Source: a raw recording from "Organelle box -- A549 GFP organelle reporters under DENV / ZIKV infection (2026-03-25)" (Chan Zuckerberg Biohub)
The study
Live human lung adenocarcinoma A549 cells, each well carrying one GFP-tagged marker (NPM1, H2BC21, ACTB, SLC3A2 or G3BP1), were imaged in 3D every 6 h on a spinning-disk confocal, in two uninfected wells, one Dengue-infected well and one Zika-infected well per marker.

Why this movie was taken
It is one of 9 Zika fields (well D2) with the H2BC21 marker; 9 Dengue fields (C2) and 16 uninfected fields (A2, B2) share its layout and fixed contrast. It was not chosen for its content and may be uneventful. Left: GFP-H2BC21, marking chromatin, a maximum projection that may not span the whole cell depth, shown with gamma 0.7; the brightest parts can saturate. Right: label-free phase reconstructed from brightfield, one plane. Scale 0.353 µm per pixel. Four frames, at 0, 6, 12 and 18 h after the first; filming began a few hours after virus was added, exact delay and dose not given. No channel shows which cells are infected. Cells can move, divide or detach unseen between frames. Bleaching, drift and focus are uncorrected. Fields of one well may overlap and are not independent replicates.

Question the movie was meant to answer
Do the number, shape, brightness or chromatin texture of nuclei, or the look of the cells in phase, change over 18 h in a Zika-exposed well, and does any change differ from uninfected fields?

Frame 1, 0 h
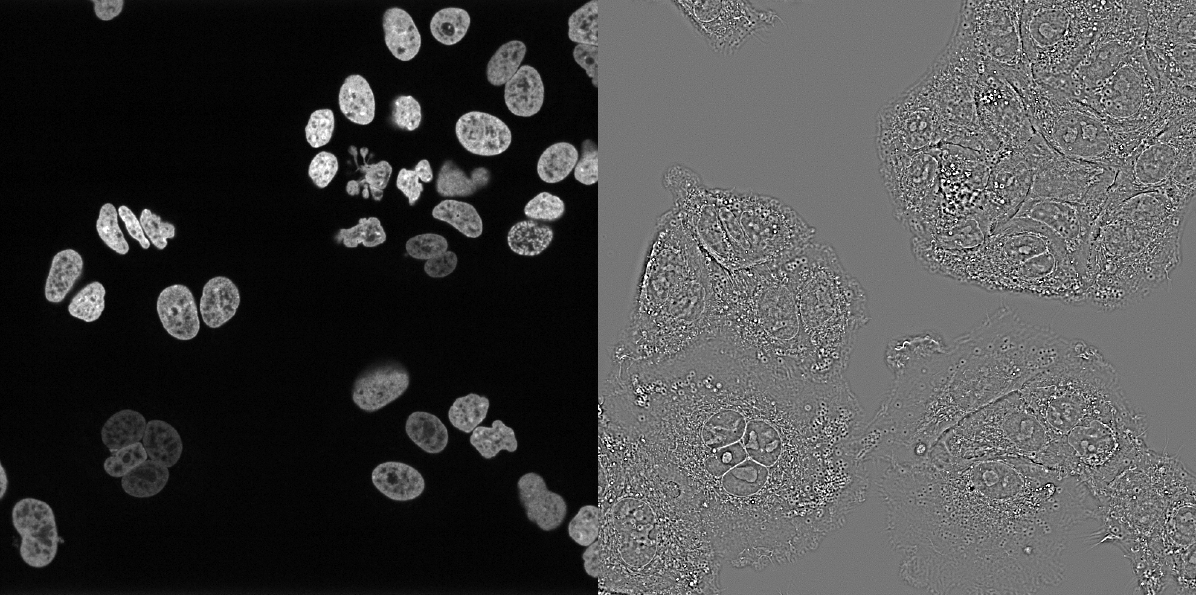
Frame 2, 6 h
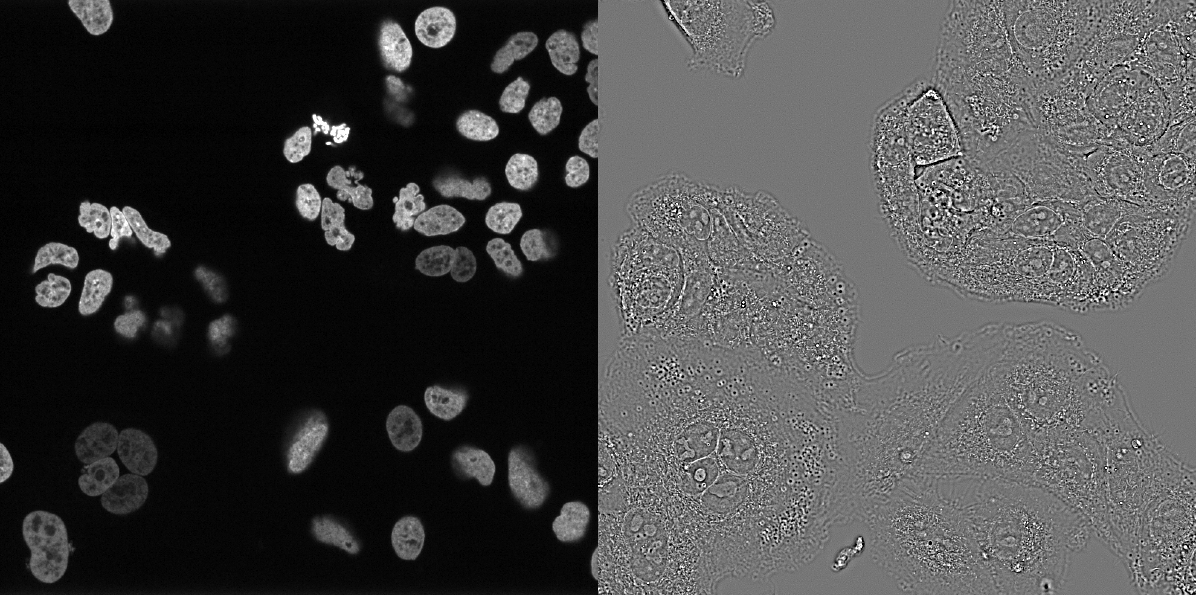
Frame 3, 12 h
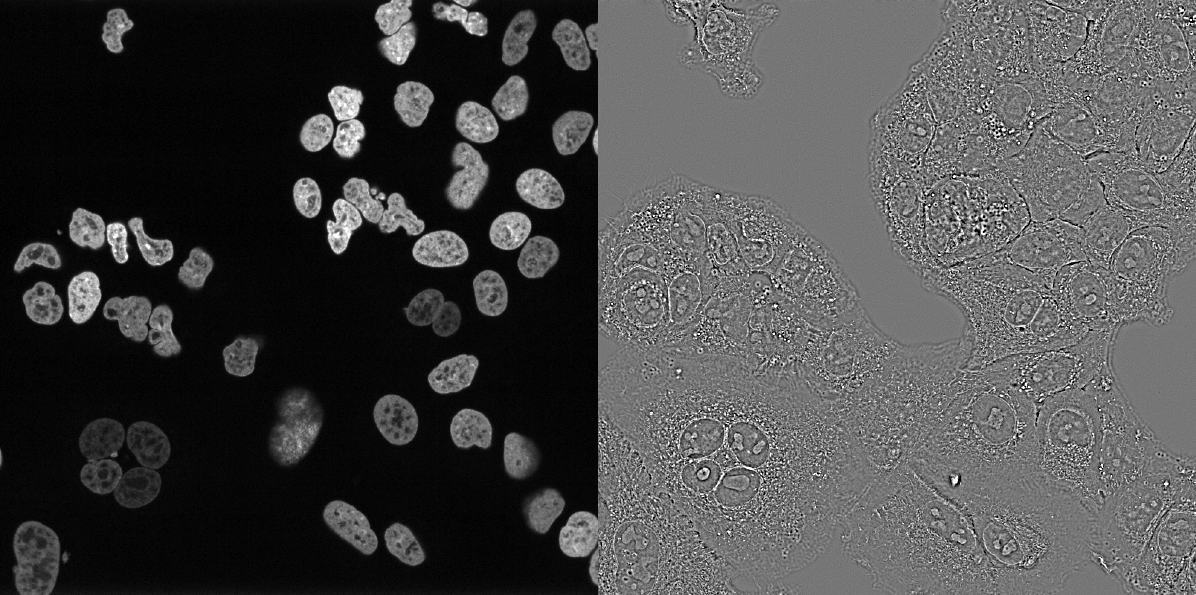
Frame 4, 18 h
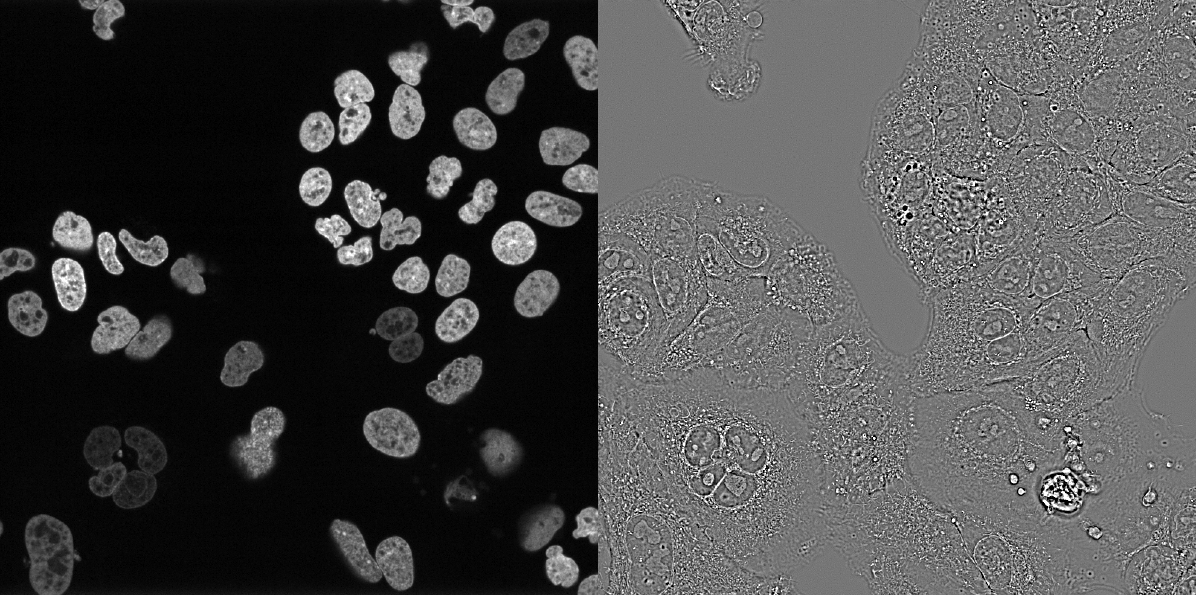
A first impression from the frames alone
A nuclear nub seems to become a separate micronucleus-like body without a visible mitosis. The larger dim nucleus has a barely resolved irregularity on its left margin at 0 h, a small nub there at 6 h and a pointed nub at 12 h. At 18 h a discrete round H2B-positive body lies just beyond that margin. The pair stays as two dim, interphase-textured nuclei throughout. This order fits a micronucleus forming by interphase budding, rather than from a lagging chromosome at mitosis, and the earlier notes do not describe it. Inference: a thin chromatin tether, an existing micronucleus rotating into view, or a dim fragment from a neighbour could look the same.

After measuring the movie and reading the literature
Nuclear "budding" is probably an existing micronucleus moving
A small chromatin body beside one nucleus seems to pinch off over 18 hours, but a blurred bump is already there in the first frame, and 4 of 6 similar bodies followed elsewhere fade, return, touch or part reversibly, so budding is not shown.

The test that would settle this, the raw z-stack at the first three times, is not available. What follows rests on one cell in four projected frames.

A dim pair of adjoining nuclei, probably one binucleate cell, sits at the lower edge of the upper island. The first reader saw a nub become a separate round body over 18 h with no mitosis, and read it as a micronucleus budding in interphase.

The structure is real. At 18 h a ring-like chromatin body of about 4.9 µm2 stands at the left margin with about 3% of the pair's projected signal. Both nuclei look interphase in all four frames.

The sequence is weaker than described. At 0 h a soft, blurred bump already lies outside the outline. At 6 h it is only a shoulder, at 12 h a pointed nub. Signal beyond the margin runs 920, 70, 308, 4,576, which is not steady growth. Detachment is not shown either: the best path from body to nucleus at 18 h never falls below 60, against a peak of 99 and background 7.

Other bodies show what such frames can do. Of six other satellites followed by eye, four change reversibly. On the bilobed nucleus of the same field, the right body touches, stands apart at 12 h and touches again, and the left does the reverse. Beside a three-nucleus cell in a Dengue field, a body's signal runs 261, 1,251, 418, 1,788 while the nuclei stay equally sharp. In an uninfected well one tip body nearly vanishes at 6 h and returns, though there the whole nucleus lost focus. Two do not reverse: a patch in ZIKV_6, and a body in the main field's four-nucleus cell, seen only from 12 h.

The best explanation is a pre-existing micronucleus shifting around the nuclear edge and in depth: about 70%, inferred. Against it, blur alone matches the 0 h peak but not its five-fold lower total, the target nucleus is sharp throughout, and the 12 h nub is not brighter than the rim, as overlap might make it. An attached bud turning into profile is next (16%), then true budding to a free body (8%) and a stray fragment (5%).

Interphase budding was filmed in HeLa H2B-GFP cells, with conversion to micronuclei rare, and with a stalk in COLO 320DM cells. Micronuclei mostly persist. Zika-linked micronuclei in neural progenitors followed faulty divisions. A role for Zika is untested here, and nothing new is demonstrated.

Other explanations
1. A bud or bleb present from the start that grows or turns into profile and stays attached: about 16%. For: 18 h saddle well above background (60 vs 7), continuous nub at 6 and 12 h. Against: ring-like shape, partial gap to 23, body brighter than the rim at 18 h.
2. True interphase budding that ends in a free micronucleus (first reader): about 8%. For: order at 6, 12 and 18 h, no mitosis, the rim test not showing overlap, known if rare process. Against: bump at 0 h, less at 6 h, detachment not shown, 4 of 6 reversible comparators.
3. A fragment from another cell: about 5%. For: fragmented bright nuclei in the same island. Against: peak similar to the dim parent, something on the same side in 4 of 4 frames.
4. Noise, splice or saturation: under 1%.
Zika as cause: untested. Infection of this cell is unknown, and one comparable body each occurs in an uninfected and a Dengue field.

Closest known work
Nearest: PMC2851613 (passages opened). HeLa H2B-GFP time lapse: micronuclei from lagging chromatids or bridges, stably kept for up to one cell cycle; 147 of 344 buds arose from interphase nuclei, and some buds appeared to become micronuclei at quite low frequency. Same: marker type and the process claimed. Differs: HeLa, hydroxyurea, many cells. Left as new here: nothing demonstrated.
PMC3206950 (passages opened): interphase budding through lamina breaks with a chromatin stalk, coupled to blebbing. Differs: COLO 320DM, lamin marker, stalk seen.
PMC7502055 (passages opened): most micronuclei in HeLa-H2B-GFP persist unchanged, which fits a pre-existing body. Differs: cell line, etoposide.
PMC5180086 (passages opened): Zika-infected neural progenitors show lagging chromosomes and micronuclei after division. Differs: cell type, mitotic route.
PMC11883274 (listing only): nuclear blebs and chromatin packing; not opened.

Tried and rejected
Automated satellite counting over 24 frames finds the 18 h body but also fragmented and lobed nuclei, and misses the target at 0 to 12 h; no rate is claimed. Single-line saddle scores jumped onto texture inside nuclei; replaced by best-path saddles. Rim-overlap test at 12 h: negative. Blur test: peak matches, total signal does not. DENV_2 readings in a check were taken off the body at 0 and 12 h and are replaced by a check, where it is faintly visible at 0 h too. Summed intensity in a maximum projection is not read as chromatin content. Phase does not resolve the body in any frame.

